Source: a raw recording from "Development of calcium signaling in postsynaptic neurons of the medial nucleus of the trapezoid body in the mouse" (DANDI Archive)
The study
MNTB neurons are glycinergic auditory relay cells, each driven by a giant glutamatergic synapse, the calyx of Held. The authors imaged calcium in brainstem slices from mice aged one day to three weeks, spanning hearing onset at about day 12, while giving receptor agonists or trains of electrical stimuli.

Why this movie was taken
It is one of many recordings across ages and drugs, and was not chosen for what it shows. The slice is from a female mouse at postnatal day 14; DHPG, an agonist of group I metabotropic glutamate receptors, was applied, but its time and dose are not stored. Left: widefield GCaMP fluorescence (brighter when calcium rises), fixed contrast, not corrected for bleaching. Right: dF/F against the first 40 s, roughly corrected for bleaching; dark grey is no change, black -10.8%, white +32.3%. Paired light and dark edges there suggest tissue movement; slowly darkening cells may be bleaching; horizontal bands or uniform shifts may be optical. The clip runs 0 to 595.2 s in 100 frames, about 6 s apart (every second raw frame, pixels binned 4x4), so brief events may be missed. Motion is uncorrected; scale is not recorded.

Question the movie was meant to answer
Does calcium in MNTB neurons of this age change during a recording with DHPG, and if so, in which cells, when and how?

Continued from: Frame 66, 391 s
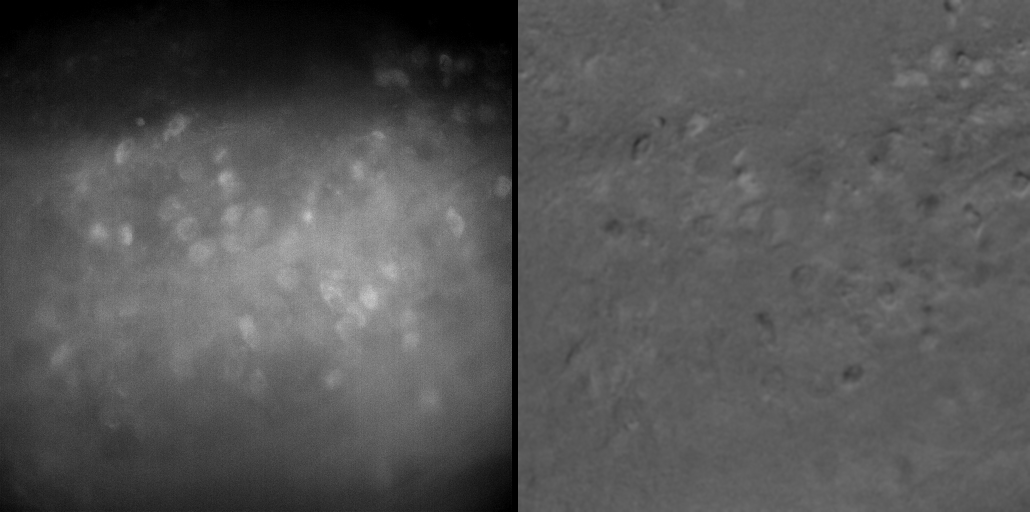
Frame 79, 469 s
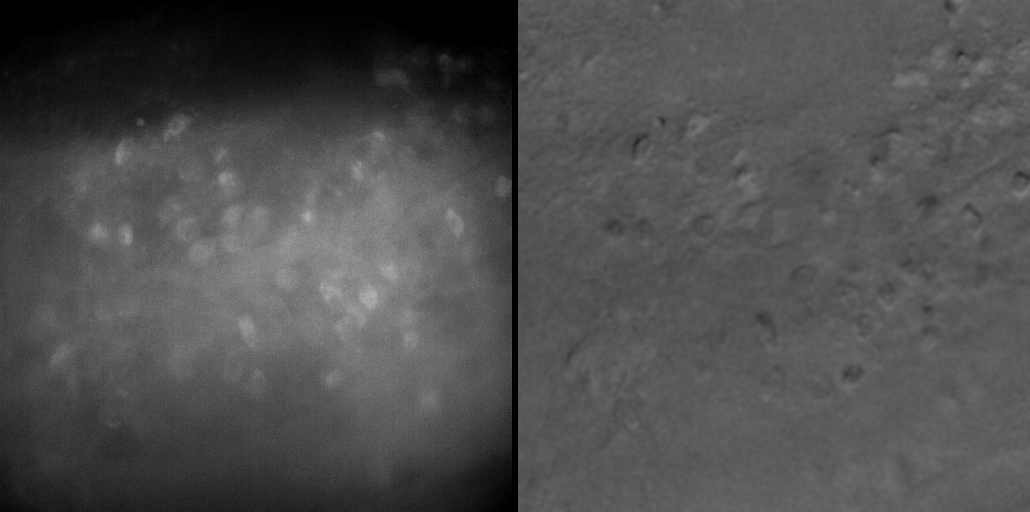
The responding MNTB somata keep returning toward their earlier fluorescence, falling from about 25% above it at 391 s to little more than 10% at 469 s. The decay is slow and does not reverse or oscillate, so nothing suggests a second wave of store release. Recovery of calcium after a sustained stimulus is the likely main process, with bleaching adding to it: the non-responding somata also lose fluorescence over this stretch, but less.

Raw fluorescence between cells slips down too. In dF/F the cell-rich zone falls slightly further but remains a little above baseline, while the margins lose less, so imperfect bleaching correction or residual banding explains that difference.

Several somata in the main cluster, including the neighbouring dark pair, stand out a little more darkly by 469 s, and a faint cell near its edge gains a ring-like outline. Faster bleaching of bright in-focus cells or slow refocusing could do this; a real fall in resting calcium is possible but unsupported. Cells in the dim margin are paler than at the start but fading, with displacement still visible at their borders.

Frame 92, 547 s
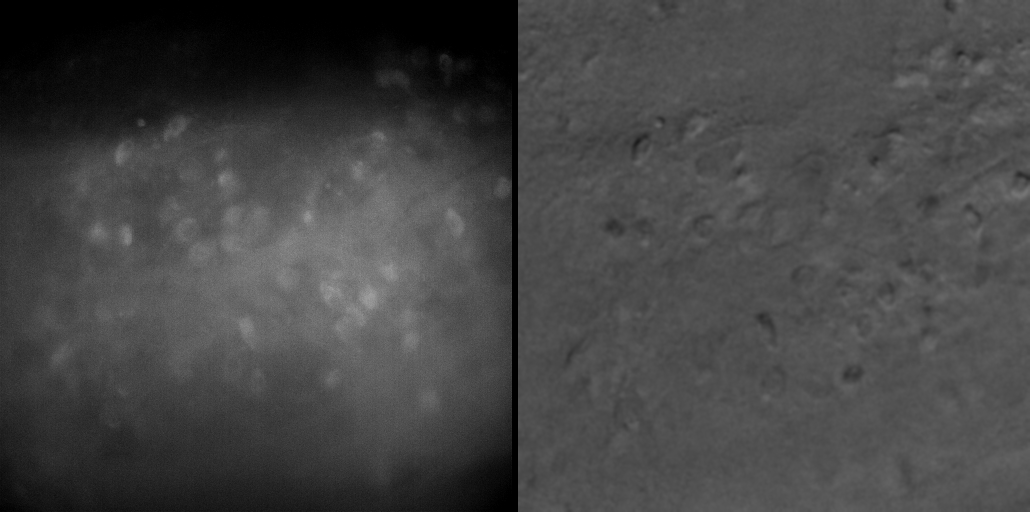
The responding MNTB somata complete most of their recovery by 547 s: their fluorescence above local surroundings is back to about its level before the rise. A decline over more than three minutes, without oscillation, fits slow washout or gradual calcium removal, while bleaching also lowers the endpoint. Equal brightness therefore does not prove that calcium has returned exactly to rest.

Raw fluorescence slips down in the surrounding tissue as well, and dF/F drifts slightly lower but stays a little above baseline, as bleaching and fading haze would produce. The non-responding somata lose a few percent more over the same interval and remain dark.

Other local changes point to the slice still moving. A few faint somata show clearer dark outlines or centres and a tiny dark spot at the nucleus edge has become a light-dark pair. Such mixed edges reflect displacement or refocusing; the even fading of whole responding somata is a different process. The cells in the dim margin keep a little extra brightness together with their mixed edges.

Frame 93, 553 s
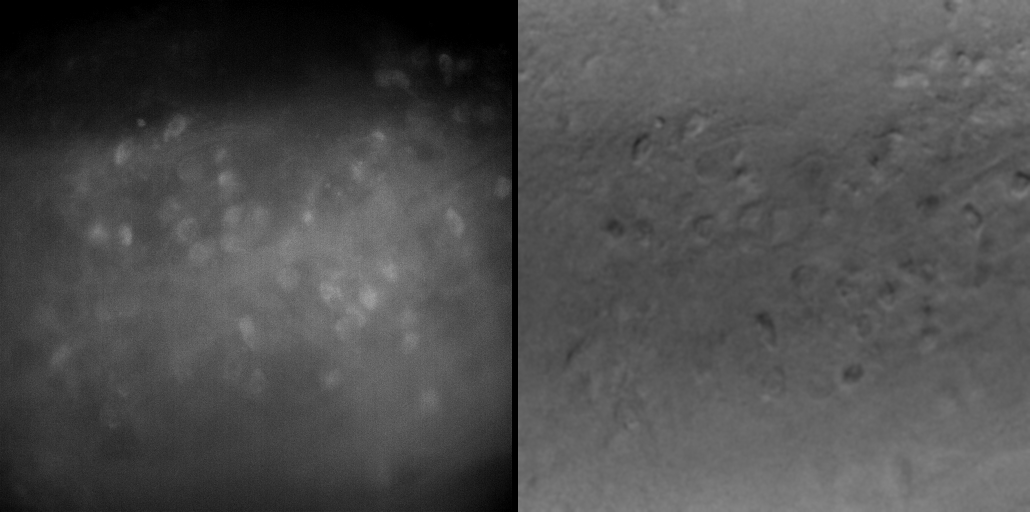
MNTB neurons show no new calcium response between 547 and 553 s; the somata that rose earlier stay near their pre-rise fluorescence. dF/F jumps along both margins within one sample while the cell-rich zone stays about level, and the brightening crosses sparsely and densely labelled tissue as smooth bands that ignore cell outlines. This repeats the optical banding seen since 72 s, so it is not evidence of calcium rising in neuropil or glia.

The somata themselves barely change. The compact dark soma and the elongated one near it, neither of which responded, keep their shape and contrast. Among the clustered somata, a few dark spots and partial outlines shift slightly, as a small movement or refocusing would produce. Renewed store release through mGluR1 or mGluR5 should instead fill a soma with signal, as whole somata filled during the earlier rise. The return to near-baseline suggests that the stimulus has ended or that the response has faded.

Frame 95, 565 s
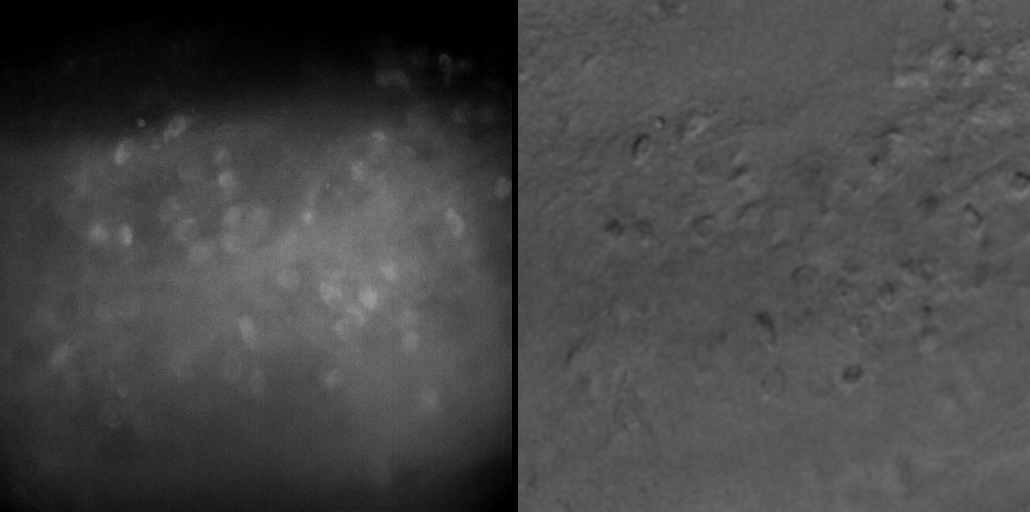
MNTB neurons show no renewed calcium rise through 565 s, and those that responded earlier remain close to their pre-rise fluorescence. The brightening along both margins at 553 s fades over the next two samples, mostly gone by 565 s, while the cell-rich zone barely changes and stays a little above baseline. Loss of the bands across sparsely and densely labelled tissue alike again points to changing illumination or stray light, not to neuropil or glia clearing calcium.

The compact dark soma and the elongated one near it keep their shape and contrast as the bands fade, so bleaching or a lasting shift explains them better than the banding. Among the clustered cells, one labelled soma looks slightly paler, but a dark edge lies directly beside it and its raw fluorescence does not rise, which favours displacement over store release. No soma fills with signal again or oscillates, so there is no second response large enough to resolve.

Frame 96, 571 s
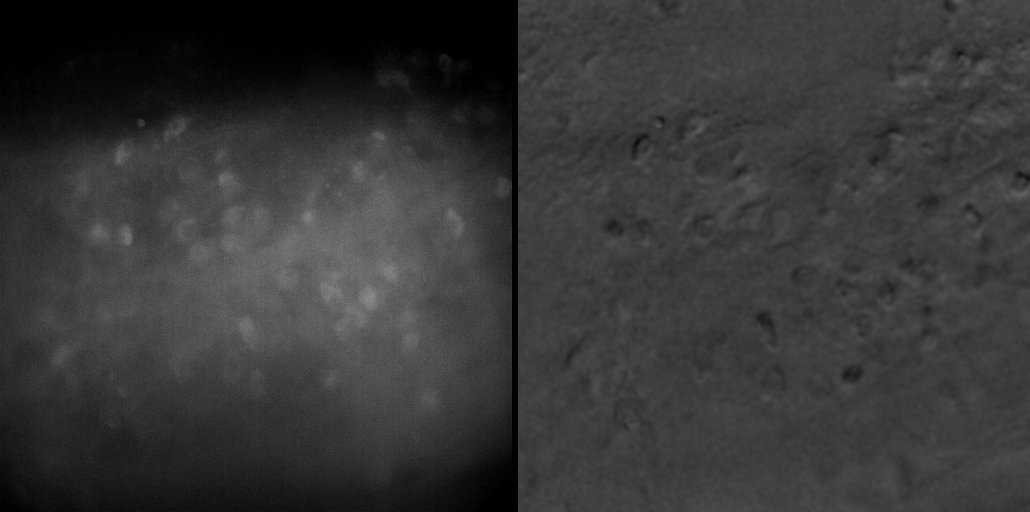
MNTB neurons show no cell-specific calcium event at 571 s. What changes is the whole field: dF/F falls by about 3% to the no-change level in somata, intervening tissue and the sparsely labelled margin alike. Cells that had risen and cells that had not lose a similar fraction of their own fluorescence across this step. Neuropil, glia and both groups of neurons would hardly clear calcium so evenly together, so a drop in illumination, stray light or focus is much likelier. The step removes only the last part of the diffuse elevation, most of which had already gone.

The compact dark soma and the elongated one near it keep their contrast and now sit below their own baseline. Added haze therefore cannot be the main cause of their darkness; bleaching or drift remains likelier than a fall in resting calcium. The slightly paler clustered soma dims with its surroundings and keeps its dark edge, which again favours displacement over store release.

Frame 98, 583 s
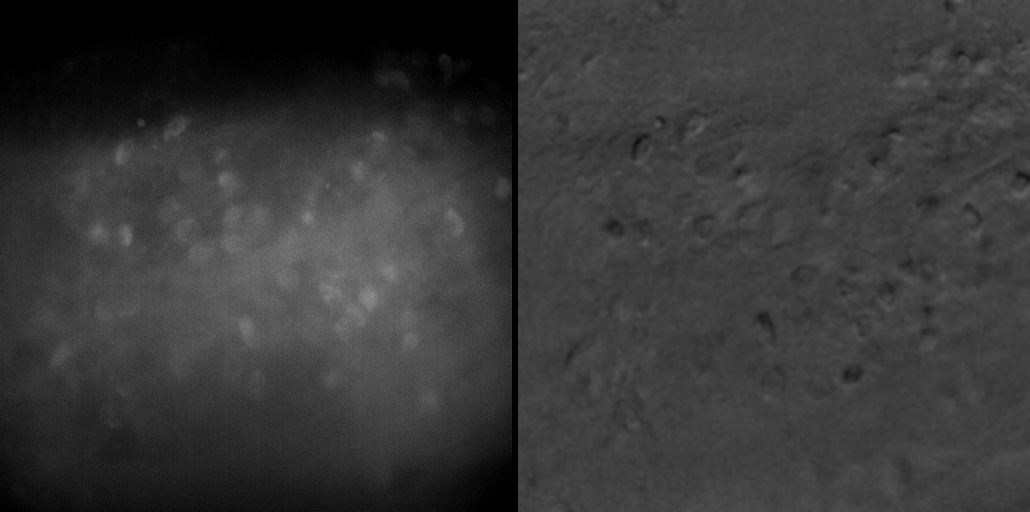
MNTB neurons stay quiet through 583 s: the cells that rose earlier hold a steady level about 10% below where they stood before the rise, and neither single cells nor groups rise again or oscillate. That shortfall probably reflects bleaching and the light step at 571 s, since non-responding somata lost more over the recording.

The diffuse elevation lost at 571 s does not return, and somata, intervening tissue and the sparsely labelled margin all stay close to the no-change level. A lasting step shared so evenly still fits a change in light or haze better than cells clearing calcium together.

The compact dark soma and the elongated one near it keep their contrast. A few faint outlines and tiny pale spots shift slightly around other cells, which slow refocusing explains better than store release, since none fills a soma. The system thus ends near rest after one slow rise and recovery in a subset of cells. Without the drug's timing or a vehicle run, linking that rise to mGluR1 or mGluR5 remains an inference.

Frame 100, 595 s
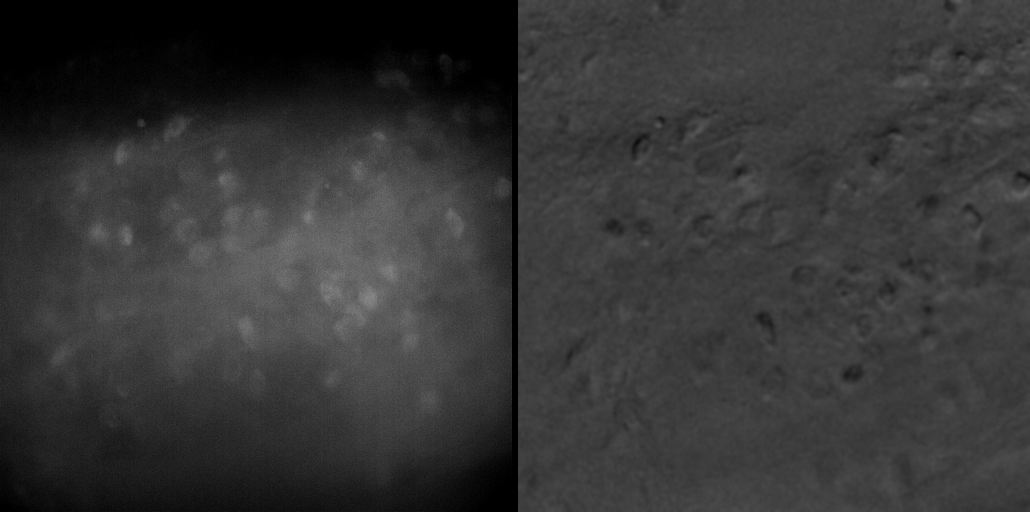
MNTB neurons end the recording at rest, with no new calcium event between 583 and 595 s. dF/F rises along both margins at 589 s and is back near the no-change level by 595 s, while the cell-rich zone barely follows. This is the recurring optical banding, not a late neuropil or glial signal.

The compact dark soma and the elongated one near it keep their contrast. The neighbouring dark pair in the main cluster looks slightly rounder, and a faint dark patch appears beside a pale one around a dim cell, as slow refocusing would produce.

Over the whole clip, a subset of labelled somata made one slow, reversible rise: it began at about 175-200 s, peaked near 40% at 318-342 s and had mostly recovered by 547 s. At P14, some of these cells therefore probably still raise calcium when group I receptors are driven, while others showed no rise. Without drug timing, an antagonist or a vehicle run, DHPG is the likely cause but not a demonstrated one.

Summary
Each MNTB principal neuron is driven by one calyx of Held and sends glycinergic inhibition to other auditory nuclei. In other neurons, DHPG acts through mGluR1/5 and Gq to raise calcium, and mGluR5 is reported on both sides of MNTB synapses [PMC13648617]. Here about 20 of some 55 resolved cells made one slow, reversible rise. It began at about 175-200 s, peaked near 40% above local pre-rise fluorescence at 318-342 s, and was back to about that level by 547 s. They lie mostly in the half of the nucleus nearest the dim margin, and in that margin. The other somata did not rise, and many lost fluorescence from about 130 s on. A separate diffuse elevation started at about 132 s, peaked at 253-301 s, fell sharply at 307-313 s and faded. It added and lost nearly equal light in bright and dim tissue, so it was mostly haze or stray light. Fast bands at both margins (first at 72 s, then 102, 114, 271, 553 and 589 s, among others) were probably optical. Paired edges show that the slice moved.

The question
This movie answers much of it. Calcium probably rose in a subset of labelled cells: whole somata brightened without sharpening, started and peaked within about 30 s of one another, and kept rising while the diffuse light fell. Neighbours could behave oppositely. Refocusing could contribute, but would not readily give so many cells the same rise and recovery. DHPG is the likely cause: in another P14 recording with DHPG, several somata rise slowly from about 150-200 s and then decline. Drug timing, dose and a vehicle run are missing, so the link to mGluR1/5 is unproven. Whether every responder is a principal neuron is also unknown, and brief events may be missed.

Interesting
1. The somatic rise took over two minutes to peak and more than three to recover, without oscillation. This suggests slow drug arrival, or sustained influx (such as store-operated entry) following release. Moderate confidence that it is calcium, low confidence in the route. Test with a timed, fast DHPG application, mGluR1 and mGluR5 antagonists, store depletion and calcium-free solution.

2. Responders and non-responders sit side by side, yet responders concentrate toward one side of the nucleus. Cells may differ in mGluR1/5 expression, health or depth, or form a regional gradient in the nucleus. The split is clear; its cause is not. Test with cell-type markers, receptor labelling, a map along the tonotopic axis and a final depolarizing challenge to all cells.

3. The non-responding somata hold their contrast to about 126 s, then lose it, the compact one by about half at the end. Bleaching alone does not predict that late start. A focus or medium change as the solution was switched, or a fall in calcium, could add to it. Low confidence. Test with a calcium-insensitive co-label, focus tracking and vehicle exchange.

